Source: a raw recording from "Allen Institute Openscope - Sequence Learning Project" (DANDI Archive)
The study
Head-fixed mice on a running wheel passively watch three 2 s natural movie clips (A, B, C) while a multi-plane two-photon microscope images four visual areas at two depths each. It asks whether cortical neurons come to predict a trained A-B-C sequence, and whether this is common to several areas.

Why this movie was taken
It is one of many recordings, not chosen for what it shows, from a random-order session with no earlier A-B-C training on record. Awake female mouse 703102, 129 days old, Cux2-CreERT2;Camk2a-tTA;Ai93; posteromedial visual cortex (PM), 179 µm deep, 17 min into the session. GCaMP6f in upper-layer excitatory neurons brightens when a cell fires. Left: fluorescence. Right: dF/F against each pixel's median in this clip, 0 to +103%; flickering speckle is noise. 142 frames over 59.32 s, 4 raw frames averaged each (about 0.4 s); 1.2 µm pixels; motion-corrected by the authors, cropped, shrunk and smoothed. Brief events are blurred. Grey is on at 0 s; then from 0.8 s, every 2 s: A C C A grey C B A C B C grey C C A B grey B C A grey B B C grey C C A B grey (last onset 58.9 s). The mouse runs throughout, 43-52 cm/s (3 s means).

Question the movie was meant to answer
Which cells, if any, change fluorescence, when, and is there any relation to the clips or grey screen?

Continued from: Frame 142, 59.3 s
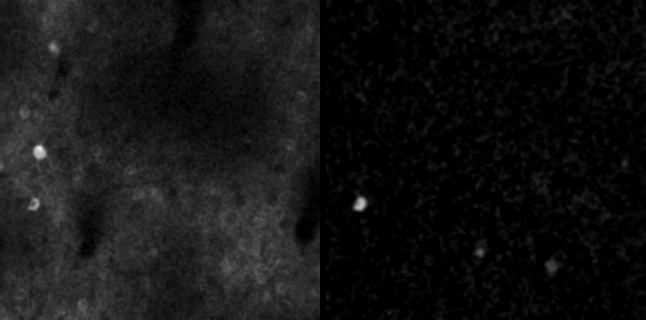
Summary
Upper-layer excitatory neurons in PM combine visual inputs into sparse firing, which GCaMP6f reports as calcium. Here mostly different cells fired at different moments of the clips, while the mouse ran throughout. A mid-field neuron was active in all eleven Cs, usually reaching a strong level about 0.6 s in, as at 3.4, 11.4, 37.4 and 51.3 s. Its neighbour fired late in all six As (strongest at 8.4, 40.4, 56.4 s), and a lower-edge cell early in all six (7.2, 55.5 s). A far-corner cell fired early in six of seven Bs, and a scattered ensemble fired together as B ended (14.7, 20.6, 32.8, 36.6, 44.6, 46.7 s), with fewer cells at 58.5 s. The first bright neuron was active in all six testable greys (0, 10, 24, 34, 42.5, 49.6 s), plus once weakly in C (21.5 s), and the second followed it in three. Calcium filled soma and branches together, as expected if spikes spread back from the soma; branches then emptied within about a second while somata took seconds.

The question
The movie answers this well for single cells. The C neuron is the strongest case: eleven of eleven, after A, B, C or grey, and weak or quiet once C's response had decayed. The two A cells are equally consistent over fewer trials. Two late-B cells fired at all seven B endings, whatever followed, and several late-C cells recur by identity. In another recording of apparently the same field and cells five days later, with clips in fixed order, the C, late-A and early-A cells again followed those moments, which supports clip content as the drive; the two bright neurons, with no grey shown, were silent. The first bright neuron fired in grey 0.3 to 1.6 s after onset, but grey, clip removal and anticipation cannot be separated. With random order, no training on record and one minute of data, this shows clip responses, not learned sequence prediction.

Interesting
First, the C neuron dipped 1.0 to 1.4 s into nine of eleven Cs and rebounded by the next averaged frame (clearest at 18.5, 22.3, 38.3, 48.4 s), but not in the last two. Two features of C may drive it, or inhibition may interrupt it. I am fairly sure of the renewed firing, not its cause. Playing C's segments shuffled or reversed, with faster imaging, would test this.

Second, context may shape some cells. A ring-shaped cell's early-C response was largest after grey (11.4, 25.2, 51.3 s), smaller after A or B and weakest after C, as adaptation would predict, and one distant neuron fired only in the two Cs that followed A (3.4, 17.2 s). The second bright neuron fired about 1.6 s into three greys, always behind the first, yet missed three. Confidence is low, as these were picked from many cells; many more trials of each transition would test them.

Third, both bright neurons have filled nuclei and slow somatic recovery. After ten seconds without a burst the first is much dimmer (59.3 s), so its brightness was largely activity-related calcium. In other work nucleus-filled GCaMP neurons respond abnormally (PMC9699699), so indicator load could slow their recovery and perhaps alter firing; I am moderately sure of the slowness only. Simultaneous electrical recording and nuclear-excluded indicator would test it.

